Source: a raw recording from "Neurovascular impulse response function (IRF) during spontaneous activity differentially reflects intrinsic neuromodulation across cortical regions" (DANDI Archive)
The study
The authors use widefield imaging of dorsal cortex in awake, head-fixed mice to ask whether the coupling between spontaneous neuronal activity and blood changes depends on neuromodulators such as norepinephrine and acetylcholine. Pupil, whisking and body movement track arousal.

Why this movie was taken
It is one of many recordings, some made before and after noradrenergic receptor blockade; this one is 60 to 70 min after injection. No stimulus is given. Female Thy1-jRGECO1a mouse Thy1_301 (genotype listed as GRAB_NE; no GRAB panel shown), with a cannula and a window over one hemisphere, anterior up (may be rotated or mirrored). Left: population neuronal calcium (jRGECO1a), -9.2 to +18.1% dF/F. Right: total haemoglobin (blood volume, from reflectance; dilating vessels brighten), -2.9 to +3.0 uM. Both show the same field as change from each pixel's clip median; brighter is more. The 54 s excerpt has 181 frames, 0.3 s apart; every second haemoglobin frame is interpolated. Maps are smoothed and single cells are not resolved. Calcium is corrected for haemoglobin absorption, but vessel artefacts can remain; motion and bleaching were not corrected for this clip. Spatial scale not recorded.

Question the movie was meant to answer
Under noradrenergic blockade, how do spontaneous calcium and blood volume vary across the cortex and over time, and how are they related?

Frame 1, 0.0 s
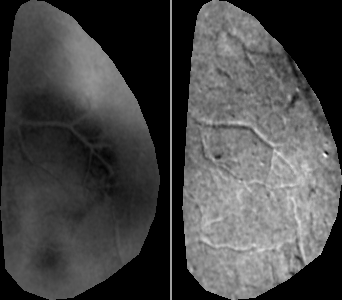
Beneath the window, cortical excitatory neurons share tissue with pial arteries, penetrating arterioles, capillaries and veins. In Thy1 lines, jRGECO1a is mainly in pyramidal cells, so each calcium pixel pools spiking and dendritic calcium from many neurons and their neuropil. Active neurons, interneurons and astrocytes normally release nitric oxide, prostanoids and potassium that relax arteriolar muscle, so blood volume typically rises a second or so after calcium. Locus coeruleus norepinephrine changes neuronal excitability and can also constrict vessels directly. With its receptors blocked, the recording asks how well spontaneous activity still predicts blood volume.

The cortex is already regionally divided. Neurons in anterolateral, probably frontal-motor, cortex are above their clip median, while a central band, probably sensorimotor, and a small posterior patch are below theirs; the remaining posterior cortex is nearer its median. Total haemoglobin does not mirror this pattern: lateral and posterior parenchyma is about 1 uM above median although the lateral neurons are quiet, anterior parenchyma is nearer its median, the anterolateral margin is lower, and several posterior surface vessels are raised, perhaps dilated. The paired light and dark edges along the large central vessel suggest slight brain displacement, so they are weak evidence for dilation. One frame cannot distinguish a vascular delay from uncoupling, because present blood volume partly reflects earlier activity.

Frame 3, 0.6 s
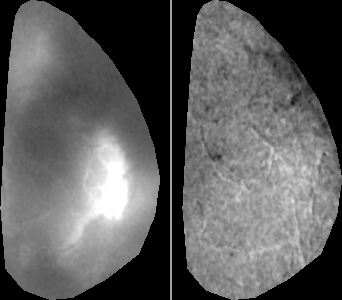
Pyramidal neurons in posterolateral cortex, probably the whisker somatosensory field, have fired together in a strong spontaneous burst. Much of this territory was below its median at 0.0 s, so local excitatory circuits have switched quickly from quiet to active. Whisking energy averaged over these first 2 s is about three times its resting value, the highest in the clip, while pupil and body movement are ordinary. Thalamic input during whisking is therefore a good candidate, although a 2 s average cannot show whether whisking came first, and a slow-wave-like up state remains possible.

Calcium rose within 0.3 s along an arm reaching posteromedially. By 0.6 s the lateral core had climbed to the display ceiling while the arm narrowed, so regions are peaking at different times. Anteromedial, probably motor, neurons brightened mainly in the second step, perhaps through sensory-motor connections, while anterolateral activity subsided.

Blood volume shows no comparable surge. The faint lateral elevation over the focus was already about 1 uM at 0.0 s and has hardly changed, so it preceded the burst and is not its response. The central vessel's paired edges have largely vanished, supporting transient displacement.

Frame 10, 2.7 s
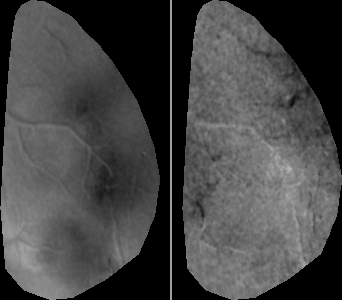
The lateral burst ends quickly while activity passes to other cortical areas. Calcium in the core drops sharply by 0.9 s; by 1.2 s a sharply bounded anterior territory, probably limb sensorimotor cortex, is active and medial cortex has risen broadly. The medial rise fades after 1.8 s, with posteromedial neurons staying active longest. Whisking remains above rest on average in these seconds, so whisking-related input could sustain the medial activity. Spread through cortico-cortical or thalamic loops, or separate inputs arriving in turn, would look similar.

By 2.7 s the burst site is among the quietest cortex, probably through inhibition, adaptation or loss of synaptic drive. Haemoglobin absorption alone is an unlikely cause, because blood volume there is falling rather than rising.

That fall is the main vascular event: tissue over the former focus goes from about 1 uM above its median at 0.6 s to near it by 2.7 s. A compact patch around the lateral branches still looks brighter than its surroundings, but only because it is draining more slowly. About 2 s after a strong calcium peak, no local filling has appeared, so this burst does not by itself demonstrate delayed dilation; earlier quiet may still be draining the tissue. Paired vessel edges at 1.8–2.4 s reflect slight brain displacement, with no body movement recorded.

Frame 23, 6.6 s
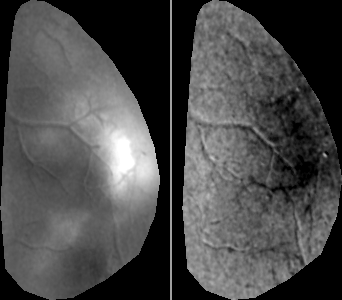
Lateral cortex alternates between silence and brief synchronous firing. Its pyramidal population stays low from 2.7 to 4.8 s while medial activity fades, then bursts at 5.1–5.4 s, collapses by 6.0 s and fires harder at 6.6 s, reaching the display ceiling just anterolateral to the earlier quiet core. Recurrent excitation cut short by inhibition or adaptation could produce this, as could repeated thalamic input. Whisking has returned to rest, so whisker movement is an unlikely trigger for these bursts. Posterior cortex follows a different course: it is suppressed at 5.4 s, and a posterior patch is modestly active at 6.6 s.

Lateral blood volume keeps falling, crossing its median by about 3.9 s. A deficit spreads through anterolateral and lateral cortex, reaches about 2–3 uM below median by 6.0 s, and lies beneath the new burst. Arterioles may be following the preceding silence with a delay, so this opposition need not mean inverted coupling; active constriction is also possible. Calcium swings while haemoglobin stays low, so absorption cannot explain the bursts. Paired vessel edges again suggest displacement.

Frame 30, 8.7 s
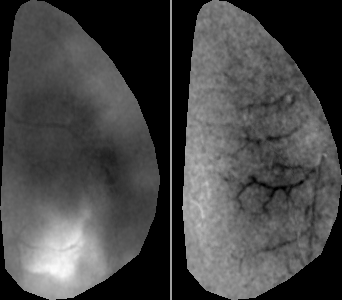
Synchronous firing has passed from lateral cortex to the anterior territory, then to posterior, probably visual, cortex. The lateral burst falls sharply by 6.9 s and breaks into weak patches by 7.2 s, and posterior neurons flicker weakly at 7.5 s. Probable limb sensorimotor neurons peak at 8.1 s, and posterior neurons go from quiet to strongly active between 8.1 and 8.7 s, with a transient arm toward the whisker field that shrinks by 8.7 s. The former lateral focus is now among the quietest cortex. Successive thalamic inputs or cortico-cortical recruitment could both give this order.

Lateral parenchyma is partly refilled: its blood volume rises from almost 3 uM below median at 6.0 s to about 1 uM below, and only the tissue toward the anterolateral side is back near median. Most of this gain comes between 7.5 and 8.7 s, 2–3 s after the 5.1–5.4 s burst and about 2 s after the stronger 6.6 s one. That suits delayed coupling, though passive recovery from the trough is possible. Branching vessels entering from the lateral side, probably middle cerebral artery branches, remain low without paired edges, favouring lingering constriction over displacement. Posterior blood volume has no matching surge yet, but its burst is too recent to judge.

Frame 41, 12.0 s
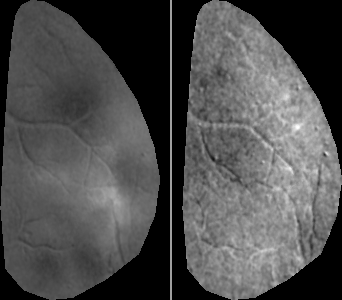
Posterior, probably visual, cortex fires in repeated synchronous bursts rather than one sustained response. Its calcium collapses by 9.3 s, is strong again at 9.9–10.2 s, falls by 10.5 s, returns at 11.1–11.4 s and drops below median in patches by 12.0 s, an interval of a little over a second between bursts. Recurrent excitation curtailed by inhibition or adaptation, or rhythmic thalamic drive, could pace this. A neighbouring posterolateral population keeps firing between the later bursts, suggesting partly independent input, while the anterior territory activates briefly at 9.3 s and then becomes quiet.

The probable middle cerebral artery branches are lowest at about 9.6 s, begin to recover at 10.2 s and pass their median near 11.7 s, consistent with relaxation after constriction. Blood volume climbs over most of the hemisphere at once, including lateral and anterolateral tissue that has been largely quiet, so local calcium alone explains it poorly. Posterior tissue joins this climb, from about 1 uM below median at 9.6 s to 0.5 above at 12.0 s, 2–3 s after its bursts began; delayed coupling and the shared rise cannot be separated here. Central and anteromedial parenchyma is slower and still lower. Whisking, movement and pupil are unchanged, giving no sign of an arousal event behind the shared rise. Vessel edges in both maps indicate displacement, so the large central vessel is poor evidence for dilation.

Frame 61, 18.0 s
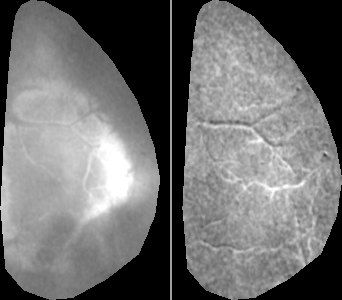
Lateral pial arterioles, probably middle cerebral artery branches, dilate strongly while the neurons beneath them cycle through bursts and silence. At 12.9 s calcium rises along the whisker field and a posteromedial arm; by 14.1–14.4 s this splits into lateral and posterior foci, then shrinks to a small patch by 15.0 s. Anterolateral neurons fire hard at 15.3–15.6 s as medial and posterior cortex goes deeply quiet, and fade by 16.2 s. Lateral neurons then burst to the display ceiling at 16.8 s, and again at 17.7–18.0 s with broad medial recruitment.

The branching vessel is above its median from about 12 s, is near its brightest from 13 to 17 s and begins to fade at 18.0 s. It brightens without paired edges, so dilation fits better than displacement. Surrounding parenchyma fills with it. The rise was under way before the 12.9–14.4 s lateral bursts, so these could have prolonged it but did not start it; earlier posterolateral firing or slow vasomotion could have. Whisking is at rest and the pupil steady, so an arousal-driven cause has no support in the behaviour. The 18.0 s burst is too recent to have shaped the present blood volume.

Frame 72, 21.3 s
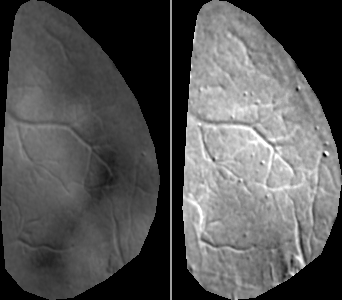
Cortical activity breaks into short regional bursts and then largely falls silent, while blood volume rises over much of the anterior and central cortex. Posterior, probably visual, neurons fire to the display ceiling at 18.6 s as lateral firing weakens. They collapse by 19.2 s, when lateral neurons strengthen again. Only a posterolateral patch stays strong at 19.8 s. Probable limb sensorimotor and central neurons recover by 20.7 s and subside by 21.3 s, leaving the former lateral core and a posterior patch deeply quiet, probably through inhibition or adaptation.

From about 19.5 s, anterior and central parenchyma fills progressively after a brief dip, roughly 2–3 s after the broad recruitment at 18.0–18.6 s, consistent with delayed dilation. Frontal tissue is also raised, and it had fired at 16.8–18.0 s, so it fits the same delay. Posterior cortex, however, does not fill 2–3 s after its strong burst and had been draining before it, so coupling is uneven between regions. Whisking and pupil stay at rest, so an arousal event is not needed to explain the filling. A posteromedial vessel brightens too; it is already bright at 20.4 s, when paired edges are nearly absent, so it is probably dilated, although edges at 21.3 s blur its size.

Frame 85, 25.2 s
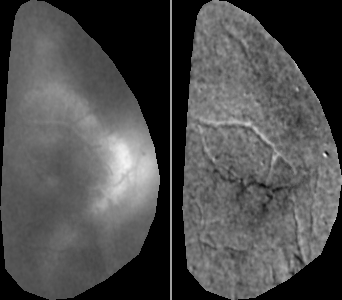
Lateral, probably whisker, neurons keep bursting while their arterial supply swings from dilated to constricted. They go from silence to near the display ceiling by 21.9 s, are quiet by 22.5–22.8 s as the anterior sensorimotor territory fires, and burst again at 23.7–24.0 s while that territory is suppressed and a frontal patch is active. They cut out at 24.3 s, fire weakly at 24.6 s, then re-fire at 25.2 s along an arc joining the recovering anterior territory. Posterior cortex holds a silent band through 24.0 s, perhaps from withdrawn thalamic drive or inhibition. Whisking is at rest, so these bursts are generated without visible whisker movement.

The broad blood-volume rise drains to near median by 23.4 s. The probable middle cerebral artery branches fall steadily from about 22 s, pass their median near 23.4 s and are visibly dark from 24 s, without paired edges in the clearest frames, favouring constriction. Quieter cortex beneath their medial reach could explain this with a delay, but the 21.9 s burst produced no clear lateral filling 2 s later, weakening burst-by-burst coupling. Low near 6–10 s, high near 13–17 s and low again now, these branches may be showing slow vasomotion.

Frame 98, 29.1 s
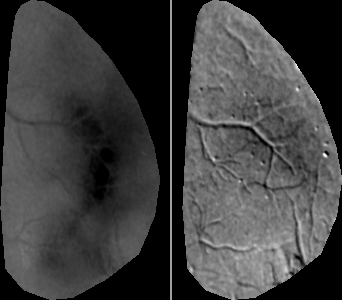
The wave of firing leaves lateral cortex, crosses to posterior, probably visual, cortex and ends in deep lateral silence. By 25.8 s the lateral burst shrinks to a posterolateral focus joined to a posteromedial arm. Posterior neurons reach the display ceiling at 26.1 s, dip as medial cortex is recruited at 26.4 s, reach the ceiling again at 27.0 s, then fade while medial activity broadens to 27.6 s. Whisking between 26 and 28 s averages about twice its resting level, so sensorimotor input may have helped recruit medial cortex, as it may have in the first 2 s. From 28.5 s the lateral core falls far below median, and silence extends into anterior sensorimotor cortex and posterior patches by 29.1 s, probably through inhibition or lost synaptic drive. Low haemoglobin there argues against absorption as the cause.

The lateral arterial branches stay dark through 28.5 s, and neighbouring anterior branches are dark by 27.9 s, nearly 3 s after the lateral burst. This favours slow vasomotion or another shared constrictor drive over burst-by-burst coupling. Posterior parenchyma, by contrast, turns upward at about 27.3 s and is above median by 28.8 s, 2–3 s after its first burst, fitting delayed local dilation. Paired vessel edges at 29.1 s show displacement, so the apparent lateral recovery is uncertain.

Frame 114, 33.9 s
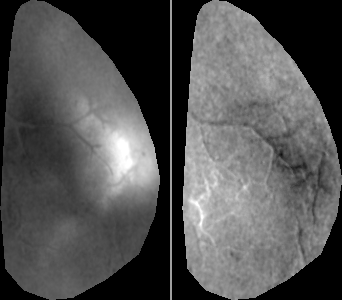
Lateral neurons emerge from prolonged silence into another burst, while two arterial territories stand in opposite states. The whisker field and neighbouring sensorimotor cortex stay deeply quiet through 30.6 s, probably through inhibition or lost drive. Anterolateral neurons then fire strongly at 31.2–31.5 s, cut out at 32.1 s, and re-fire at 32.4–33.0 s with a lateral focus joining them at first, while the lateral core remains or returns to silence. By 33.9 s lateral firing reaches the display ceiling within one 0.3 s step.

Lateral blood volume is lowest around 31–32 s, a few seconds into the silence, so delayed loss of neuronal drive may deepen the existing constriction; it begins to ease before the new burst. The artery beneath the whisker field has returned to about its median, so low supply now lies mainly in the parenchyma and the more anterior branches. Meanwhile a posteromedial vessel, at its lowest near 27.6 s, climbs to a peak at 32–33 s and is still bright without paired edges at 33.9 s, and nearby parenchyma fills, favouring dilation. The climb starts within a second of that region's last broad firing, near 27.3 s, but peaks about 5 s later, so it may be a slow coupled response as well as vasomotion. These opposite states weaken the idea of one shared vascular drive and favour territory-specific control.

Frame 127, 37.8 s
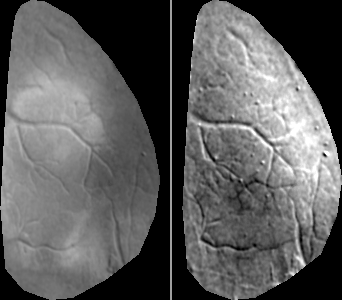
Blood supply reverses between territories while firing circulates around the cortex. The lateral burst shrinks posterolaterally by 34.5 s. At 35.1 s anterior sensorimotor and lateral neurons are deeply silent while posterior, probably visual, neurons fire modestly. Surface vessels stand out against the silent tissue and haemoglobin there is near median, so the silence is probably neuronal, through inhibition or lost drive. Within 0.3 s lateral neurons fire to the display ceiling, at 35.4–35.7 s; they are shut off by 36.3 s and reach the ceiling again at 36.6–36.9 s. Firing then moves to anterior sensorimotor cortex as a posterior patch falls silent, then broadens medially and posteriorly by 37.8 s. Lateral cortex is therefore repeating whole burst-and-silence cycles at intervals of little more than a second.

The lateral deficit was already easing before the 33.9 s burst, but the steepest filling, from near median at 36.0 s to almost 2 uM above it at 37.8 s, comes 2–3 s after the 33.9–35.7 s bursts, supporting delayed coupling under blockade. The posteromedial dilation fades, and central and posterior parenchyma drops below median; the 35.1 s posterior firing was modest, so this is weak evidence about coupling there. The reversal fits alternating vasomotion or blood redistribution. Paired vessel edges indicate displacement; the accelerometer is only marginally above rest and the pupil does not widen.

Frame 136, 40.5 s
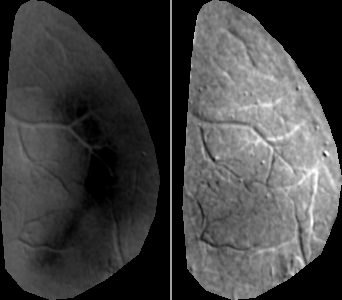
Firing sweeps through medial cortex and then gives way to widespread silence, while anterior and lateral arteries stay dilated. Anterior sensorimotor and medial neurons strengthen together by 38.4–38.7 s, and a posteromedial patch joins them. Whisking rises modestly between 38 and 40 s and body movement is at its highest in the clip, though still slight, so the medial recruitment probably accompanies a small movement. From 39.6 s the lateral core falls deeply silent, and by 40.5 s silence extends into anterior sensorimotor cortex and a posterior band, with medial activity fading last. Inhibition, adaptation or withdrawn thalamic drive could do this; because haemoglobin in the silent core is not strongly raised, absorption is an unlikely sole cause.

Lateral and anterolateral parenchyma drains partway, to about 1 uM above median by 40.5 s. The more anterior of the probable middle cerebral artery branches, clear of paired edges at 38.1 s and strongest at about 38–39 s, remain high, favouring dilation. They fit a delayed response to the 35.4–36.9 s lateral and anterior firing, but outlasting the tissue filling also fits slow, irregular vasomotion. Central blood volume recovers from its deficit about 2 s after the medial recruitment, without clear overshoot, while posterior tissue is still slightly low, so delayed coupling and passive recovery both remain possible.

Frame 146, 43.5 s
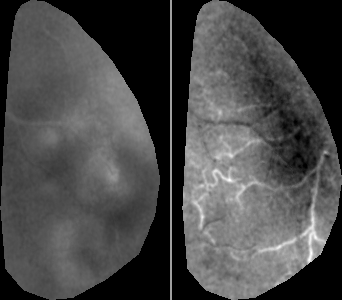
Lateral cortex loses blood volume several seconds into its silence, while arterial dilation extends into medial branches. Lateral and anterior sensorimotor neurons stay deeply quiet through 41.4 s. A compact lateral focus then flashes on at 41.7 s and is off again by 42.3 s, as posterior silence deepens. A medial focus fires at 42.6 s and the lateral one returns at 42.9–43.2 s; by 43.5 s anterolateral and posterior neurons have recovered too, moderately rather than to the display ceiling, as inhibition or adaptation probably lifts. The failed first attempt suggests that the silence ends by steps in a small local population, not through one global release.

Anterolateral and lateral parenchyma drains from about 40.5 s, passes its median near 42.0 s, about 2.4 s after the lateral core fell silent, and is low beneath the renewed firing, as at 6.6 s. This fits delayed coupling, but the deficit reaches beyond the quietest core and spares silent posterior cortex. Meanwhile tortuous medial and posterior branches brighten after displacement edges vanish, favouring genuine dilation. Medial tissue fills about 3–4 s after its 38.4–39 s firing, so delayed local dilation and territory-specific vasomotion could both contribute.

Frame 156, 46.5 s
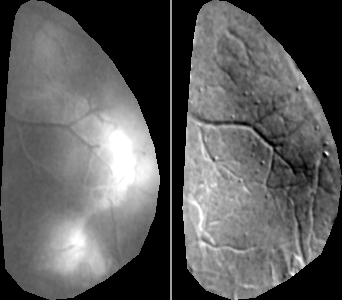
Lateral and posterior populations, which have often fired in turn, now burst together, while the lateral arterial dilation fades. Posterior and posterolateral neurons fire at 44.1–44.4 s; by 45.0 s they subside, the lateral core is deeply silent, and anterior sensorimotor and medial neurons take over. Lateral firing returns weakly at 45.9 s and vanishes in a widespread quiet moment at 46.2 s. Within the next 0.3 s lateral neurons reach the display ceiling with a strong posterior, probably visual, burst joined to theirs by a posterolateral bridge. Shared thalamic drive or cortico-cortical recruitment after a common pause could synchronise them. Whisking and body movement are at rest, so the vessel edges seen from 45.6 s do not mark a movement that could have driven the burst.

The anterolateral blood-volume deficit is deepest near 43.8 s and the lateral one near 45.0 s; both ease before the strong burst. The moderate firing at 42.9–43.5 s could explain this with delay, as could passive recovery. The probable middle cerebral artery branches and tortuous medial vessels lose their brightness between 44.1 and 45.6 s, favouring fading dilation, while a posteromedial vessel stays high, again suggesting territory-specific control.

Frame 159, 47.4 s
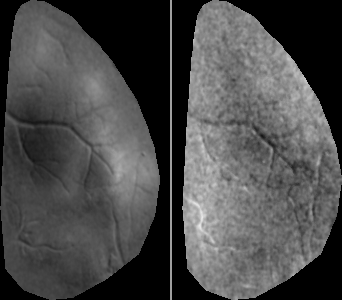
The joint lateral–posterior burst ends, but its two populations shut off separately. Lateral, probably whisker, neurons recruit neighbouring cortex by 46.8 s while posterior neurons still fire; posterior calcium then collapses by 47.1 s, and the lateral core falls from the display ceiling to a faint remnant by 47.4 s. Indicator decay lags spiking, so firing probably stopped abruptly, and the staggered ending suggests local inhibition or adaptation even if a shared input started both. Frontal neurons brighten modestly and fade, an anterolateral patch becomes weakly active, and central and medial cortex turns quiet.

Haemoglobin vessel edges are strongest at 46.8 s and largely fade by 47.4 s. This coincidence does not make the burst movement-related: whisking and body movement are at rest, and similar rhythmic displacement recurs throughout the clip. The posteromedial vessel stays bright as the edges fade, supporting real, sustained dilation. Anterolateral parenchyma continues refilling, while a central-to-lateral strip remains low. Less than 1 s after the lateral peak, this refilling probably reflects earlier activity or passive recovery; the burst's own vascular response should come later.

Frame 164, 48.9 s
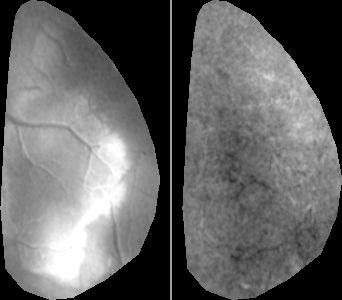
Lateral, probably whisker, and posterior, probably visual, populations now fire as a repeating pair, about once a second. Both rise by 47.7 s. Posterior neurons reach the display ceiling at 48.0 s as lateral firing fades. By 48.3 s lateral neurons are silent and central sensorimotor cortex deeply quiet, while posterior neurons have only partly subsided. The next burst starts laterally at 48.6 s, sends an arm posteriorly, and fills the bridge and posterior cortex by 48.9 s with broad medial recruitment. The changing lead favours coupled populations, each ended by inhibition or adaptation, over simple one-way spread; thalamic pacing is also possible. Whisking and movement remain at rest.

Displacement edges return at 48.0–48.6 s. Once they clear, anterolateral-to-lateral tissue is fuller, about 2.4 s after the 46.5 s burst. That is consistent with delayed coupling, although the tissue was already refilling before that burst. Posterior blood volume is about 1 uM below median and at its lowest near 48.6 s, and central and posterior branches darken, suggesting constriction. The posteromedial vessel has faded to about its median, so its dilation has ended.

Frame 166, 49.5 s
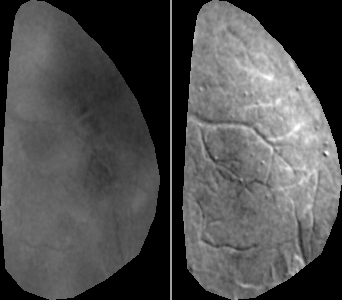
The paired lateral-posterior burst shuts off almost as one. Its calcium dims along the whole arc by 49.2 s, with remnants in the posterolateral bridge and posterior cortex, and is gone by 49.5 s. Unlike the staggered ending at 47.1-47.4 s, this fits a shared ending, perhaps network-wide inhibition or loss of common thalamic drive, although local adaptation in synchronised populations could look the same. Medial and posterior neurons settle near their median, while the lateral core and anterolateral cortex fall below it.

Anterior and anterolateral parenchyma continues to fill, and several branches there brighten, probably middle cerebral artery branches. Some were already raised at 48.9 s, when displacement edges were absent, so dilation is likely, but edges at 49.5 s blur its size. About 3 s after the 46.5 s burst, lateral filling fits delayed coupling, yet weakly active anterolateral tissue fills too, favouring an added vascular drive. Posterior cortex is still below its median, but both its tissue and its branch have turned upward since 48.6 s, about 2 s after its 46.5–46.8 s burst, as a delayed response would.

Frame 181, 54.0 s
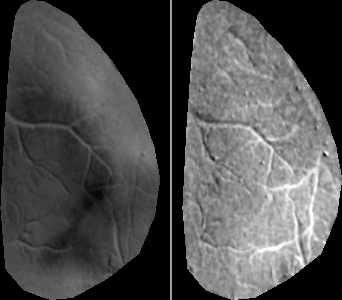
A strong arterial dilation follows the paired burst train, while the lateral neurons that took part fall silent. Posterior, probably visual, neurons continue the rhythm largely without them: they burst again at 49.8–50.1 s with the posterolateral bridge, pause at 50.4 s, fire once more at 50.7 s and fade from 51.0 s. The pair has therefore come apart, with lateral firing weak while posterior cortex keeps nearly the same interval. The probable middle cerebral artery branches and lateral parenchyma peak at 51.0–51.6 s, about 2–3 s after the 48.9 s burst and with few paired edges, confirming the dilation suspected at 49.5 s. Silence deepens in the lateral core and extends posteromedially, then into anterior sensorimotor cortex by 53.4 s, sparing the anterolateral margin, which fires at about 53 s. It outlasts the lateral filling, so inhibition or lost drive fits better than absorption alone.

From 52.5 s anterior branches fade while posterolateral and posterior ones stay dilated. Posterior tissue keeps filling, from about 1 uM below median near 48.6 s to 1 uM above it at 54.0 s, trailing its 47.7–50.7 s burst train by about 3 s. Slow summation of those bursts explains this well; vasomotion could add to it. Whisking and pupil stay near rest. Under blockade, delayed coupling appears to persist, though unevenly.

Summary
Pyramidal neurons in dorsal cortex fire in brief regional bursts, and arterioles, capillaries and veins beneath the same window respond more slowly. Lateral, probably whisker, neurons repeatedly burst and fell silent (0.6, 5.1–6.6, 16.8–18.0, 33.9, 35.4 and 36.6 s). Firing often then appeared in anterior sensorimotor, medial or posterior, probably visual, cortex, as at 8.1–8.7 and 26.1–27.0 s. Cortico-cortical or thalamic loops could link these areas; recurrent excitation ended by inhibition or adaptation probably paces each burst. Deep lateral silence lasted seconds around 28.5–31 and 39.3–41.4 s. Lateral and posterior populations fired jointly from 46.5 to 48.9 s, and posterior cortex continued alone to 50.7 s. Most bursts came with whisking and movement at rest and a small, steady pupil.

Blood volume integrated over longer periods. Probable middle cerebral artery branches were low near 6–10 s, dilated at 12–18 s and constricted at 24–28 s; anterior ones dilated again at 37–40 s, and most at 50–52 s. By 54.0 s dilation had shifted to posterolateral and posterior branches over largely quiet cortex. Delayed neurovascular signalling and vasomotion could both contribute.

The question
The movie answers this partly. Calcium changes within fractions of a second and differs by region; blood volume changes over seconds, along arterial territories. They are related loosely, with delay: across the hemisphere the correlation is near zero at the same moment and best with blood about 3 s later (mean r 0.3, above shuffled data; lateral cortex r 0.5, with lags of 2.4 and 3.6 s in the two halves of the clip). Lateral filling steepened 2–3 s after bursts at 36–38 and 49–51.6 s, and lateral loss followed silence at 31 and 42 s. Same-moment maps can therefore oppose, as at 6.6 and 46.5 s. No filling followed the 0.6, 21.9 and 25.2 s bursts, and posterior tissue responded variably. In one pre-injection clip from this mouse calcium and blood swings were about half as large and the best lag was about 1 s (r 0.2); 30–40 min after injection it was about 2 s (r 0.4). But before injection she moved throughout with a wider pupil, so the effect of blockade cannot be separated from lower arousal.

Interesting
1. Lateral and posterior neurons burst as a pair about once a second (46.5–48.9 s), with a changing lead, then parted. They may share thalamic drive or be reciprocally connected. The pairing is clear and occurred without recorded movement; its cause is uncertain, and sampling every 0.3 s could disguise faster rhythms. Image faster, then silence one area or its thalamic input.

2. A posteromedial vessel dilated about every 12 s (near 9, 21, 33 and 45 s), at times opposite to lateral supply: high while lateral tissue was low (31.5–33.9 s), both reversing by 37 s. This could be vasomotion near 0.1 Hz, blood redistribution or a slow response to medial firing. I am moderately confident of the rhythm, less of the mechanism. Measure arteriolar diameter and flow by two-photon imaging in longer recordings, with neuronal activity silenced.

3. The three clearest whisking rises (0–4, 26–28 and 38–40 s) coincided with broad medial and posteromedial firing and were followed by lateral silence. The medial link also appears in this mouse's other clips; the lateral silence did not recur in the other blockade clip, and the silence at 51–54 s had no whisking, so it may be chance. Brief arousals could interrupt the bursting. Norepinephrine normally reduces cortical synchrony (PMC10089924), and quiet head-fixed mice often fall asleep, with larger blood-volume swings (PMC7758068), so the bursts may reflect blockade, drowsiness or both. Test with electrophysiology, interneuron imaging and sleep scoring, before and after blockade.

